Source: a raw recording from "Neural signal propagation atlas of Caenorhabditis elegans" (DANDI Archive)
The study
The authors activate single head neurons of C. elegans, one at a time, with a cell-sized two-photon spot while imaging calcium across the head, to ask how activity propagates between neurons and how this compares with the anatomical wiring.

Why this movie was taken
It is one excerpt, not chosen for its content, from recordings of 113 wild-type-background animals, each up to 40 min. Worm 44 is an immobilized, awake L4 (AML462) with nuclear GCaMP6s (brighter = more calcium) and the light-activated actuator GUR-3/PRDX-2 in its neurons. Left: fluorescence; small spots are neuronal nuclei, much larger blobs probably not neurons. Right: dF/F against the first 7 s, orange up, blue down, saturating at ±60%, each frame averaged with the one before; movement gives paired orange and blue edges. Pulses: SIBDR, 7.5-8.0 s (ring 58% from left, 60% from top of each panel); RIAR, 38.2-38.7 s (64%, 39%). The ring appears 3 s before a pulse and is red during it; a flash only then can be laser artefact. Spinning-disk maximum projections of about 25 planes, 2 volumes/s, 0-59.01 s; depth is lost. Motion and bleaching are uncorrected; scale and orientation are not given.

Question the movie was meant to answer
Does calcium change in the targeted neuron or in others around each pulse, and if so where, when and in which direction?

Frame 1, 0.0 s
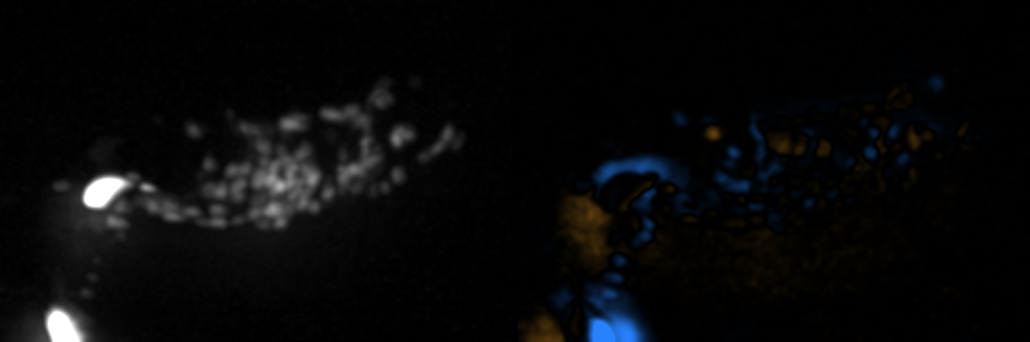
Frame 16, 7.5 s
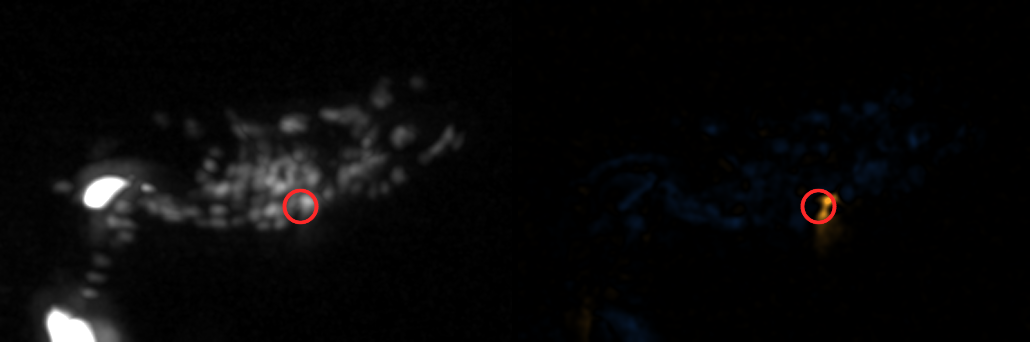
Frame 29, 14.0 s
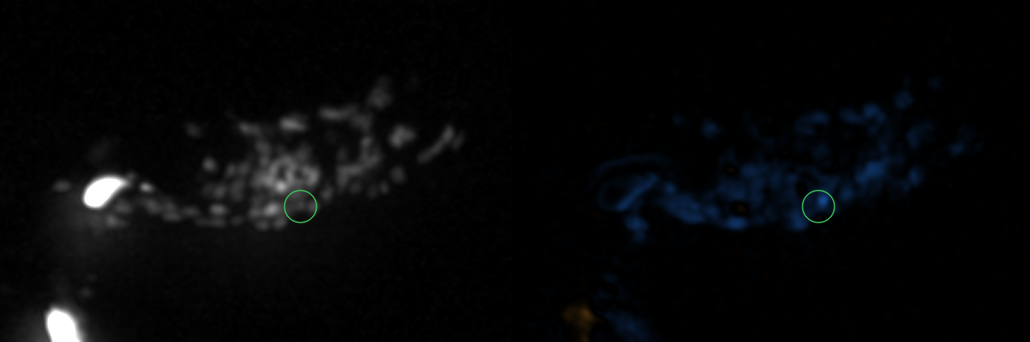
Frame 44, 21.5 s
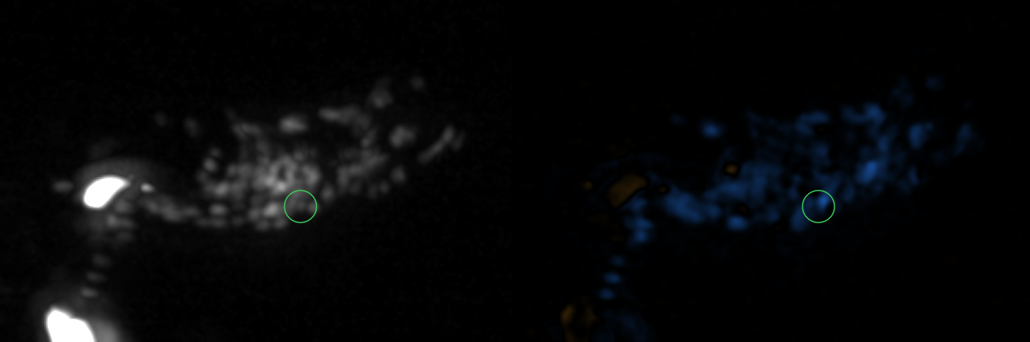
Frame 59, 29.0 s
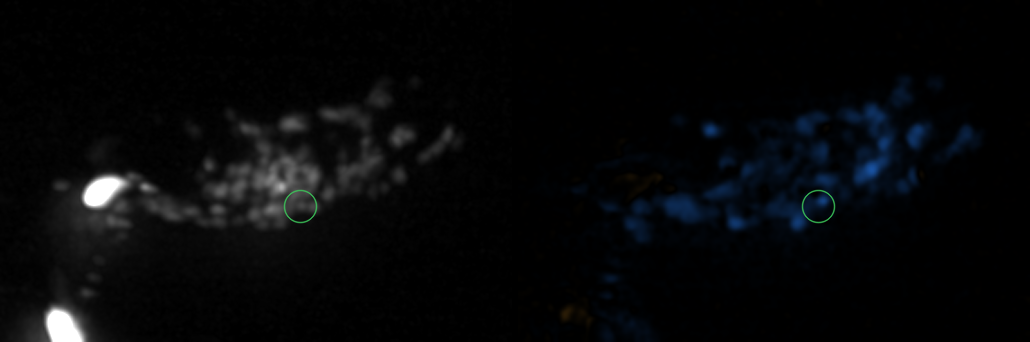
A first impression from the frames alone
Whole-network GCaMP6s decline that starts before either pulse and does not clearly level off. Seen: from the first seconds most nuclei dim smoothly (earlier readings about 93% at 6 s, 88% at 14 s, 80% at 21.5 s, nearly 75% at 34 s, median about 55% at 59 s). Neither pulse adds a step. Five other worms filmed this way ended the minute at 82-103%. This clip begins about 29 min into its recording, so bleaching at this rate cannot have run throughout. Simple exponential bleaching should slow down, and no clear slowing is seen, although these readings are not all the same measure. Inference: many neurons may be moving together to lower calcium. Options are decay from a raised state left by an earlier pulse, or entry into quiescence. Known: C. elegans sleep, including L4 lethargus and stress-induced sleep, lowers activity in many neurons. Depth drift or brighter illumination could produce the same picture.

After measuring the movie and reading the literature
Most measured worm neurons fade together in minute
In one immobilized worm, 38 of 42 measured nuclear spots in the head lost over a fifth of their calcium-sensor light in a minute (typically about half), with no extra step at two laser pulses, while two bright neighbouring bodies changed far less; whether calcium itself fell is untested.

The test that would decide this, the red calcium-insensitive marker in the same nuclei, cannot be run on these files, nor can the minutes before and after be seen. What follows is therefore about fluorescence first and calcium second.

In this larva, 38 of 42 measured nuclear spots fall below 0.8 of their starting brightness in both alternating depth sweeps; the medians end at 0.49 and 0.55. The fall is alike in dim, bright, isolated and crowded spots. The median is falling before the first laser pulse, and neither pulse adds a downward step beyond sham times. For single nuclei the early onset is less secure: 26 of 42 slope down before the pulse in both sweeps, and 19 of 42 if the moving first 1.5 s are dropped. The first reader was wrong that it does not slow; the slope halves over the minute, though no plateau is reached.

Is it the microscope? Drift is about a pixel, the ganglion stays sharp, and its out-of-focus haze falls with the nuclei, which argues against tissue sliding out of focus. A maximum projection hides depth and merges overlapping nuclei, so this is not a per-cell 3D measurement. The two bright bodies in the same channel end at 0.97-1.03 in the steadier sweep and 0.86-0.97 in the other, while 5 of 6 spots near the upper one end at 0.41-0.54; the sixth does not fall. The strain carries a GFP coelomocyte marker, so the bodies are probably calcium-blind, but that is my inference.

Bleaching stays possible, since GCaMP and GFP need not bleach equally. Against it, 1.2% per second cannot have run for 29 minutes, nuclei fall at different rates, and none of five other worms, which end at 0.85-1.04, shows it.

The likeliest reading, about even odds, is calcium relaxing from a raised shared level; this worm starts brighter than the other five, but laser gain could differ. A sleep-like state, pH change and failing health are untested. Published sleep in confined adults lowers single-neuron activity by 55%, with sleep-type neurons rising; no convincing riser is seen here.

The source-paper passages I read do not report it, and its double-exponential baseline correction could partly remove it. What is left as new is one unexplained animal showing a known kind of brain-wide decrease. The 59-second excerpt cannot show whether it is a recovery, a state change or something that repeats.

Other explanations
(1) Sleep-like quiescence, about 15%. For: published brain-wide falls of similar size. Against: no convincing rising nucleus, though depth projection could hide one; no behaviour or arousal test possible. (2) GCaMP photobleaching, about 15%. For: smooth, nearly exponential, shared; GCaMP may bleach faster than GFP; the paper itself corrects double-exponential bleaching. Against: 1.2%/s cannot have run for 29 min before the clip; same-channel bodies lose far less; five other worms end at 0.85-1.04; the rates differ between nuclei. It would need a step up in light just before the clip; no illumination log is available. (3) Falling pH or failing health, about 10%: untested. (4) Depth drift or defocus, about 5%: opposed by kept contrast, haze falling with the nuclei and no group of rising nuclei; z was not measured directly. Brief dips in alternate sweeps (about 15 and 34 s) look like motion. (5) Illumination, gain or display, about 3%: opposed by the bright bodies, whose cores are saturated, so only rims count. (6) Something else, about 2%. Response to the SIBDR pulse: opposed, as the median falls earlier and no step is added, but single-nucleus onset is resolved before the pulse in both sweeps for only 19-26 of 42.

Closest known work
Nearest: PMC6834590 (opened, passages). Average ganglion activity falls 78 +/- 10% and single neurons 55 +/- 10% in microfluidic-induced sleep, some neurons rising. Same: widespread GCaMP6s fall in a confined worm. Different: adults, behaviourally verified sleep, RIS-like risers, 7 animals. Left as new here: only one unexplained case in an L4 under optogenetic recording, without a seen riser. PMC7053779 (opened, passages): pan-neuronal GCaMP in lethargus at 93% of baseline after blue light in worms that return to sleep, red-normalised; command-neuron baseline falls independently of RIS. PMC12124738 (opened, passages): global quiescence in encapsulated aged adults with ALA and RIS active. PMC7939084 (opened): argues against broad damping in adult sleep. PMC11228852 (opened): strain paper, GFP coelomocyte marker. PMC4805538 and PMC9189131: abstracts only.

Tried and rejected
Pooled sweeps with window means gave traces stuck at 1.000 by saturated pixels; replaced by masked, parity-split discs. Halos 8-14 px from the bright bodies (0.85-0.93) fell in both sweeps; not used as the reference because they overlap nuclei and haze, but reported as going against perfect constancy. Onset at the first pulse: hinge no better than t0 = 0. Pixel search for risers: only at the upper bright body, a spot beside it, and one edge spot that swings with motion. Clipping and crowding as the cause of the fall: tested by brightness and isolation terciles, rejected. Searches on seizure, hypoxia, acute stress and dataset reanalysis found no match.

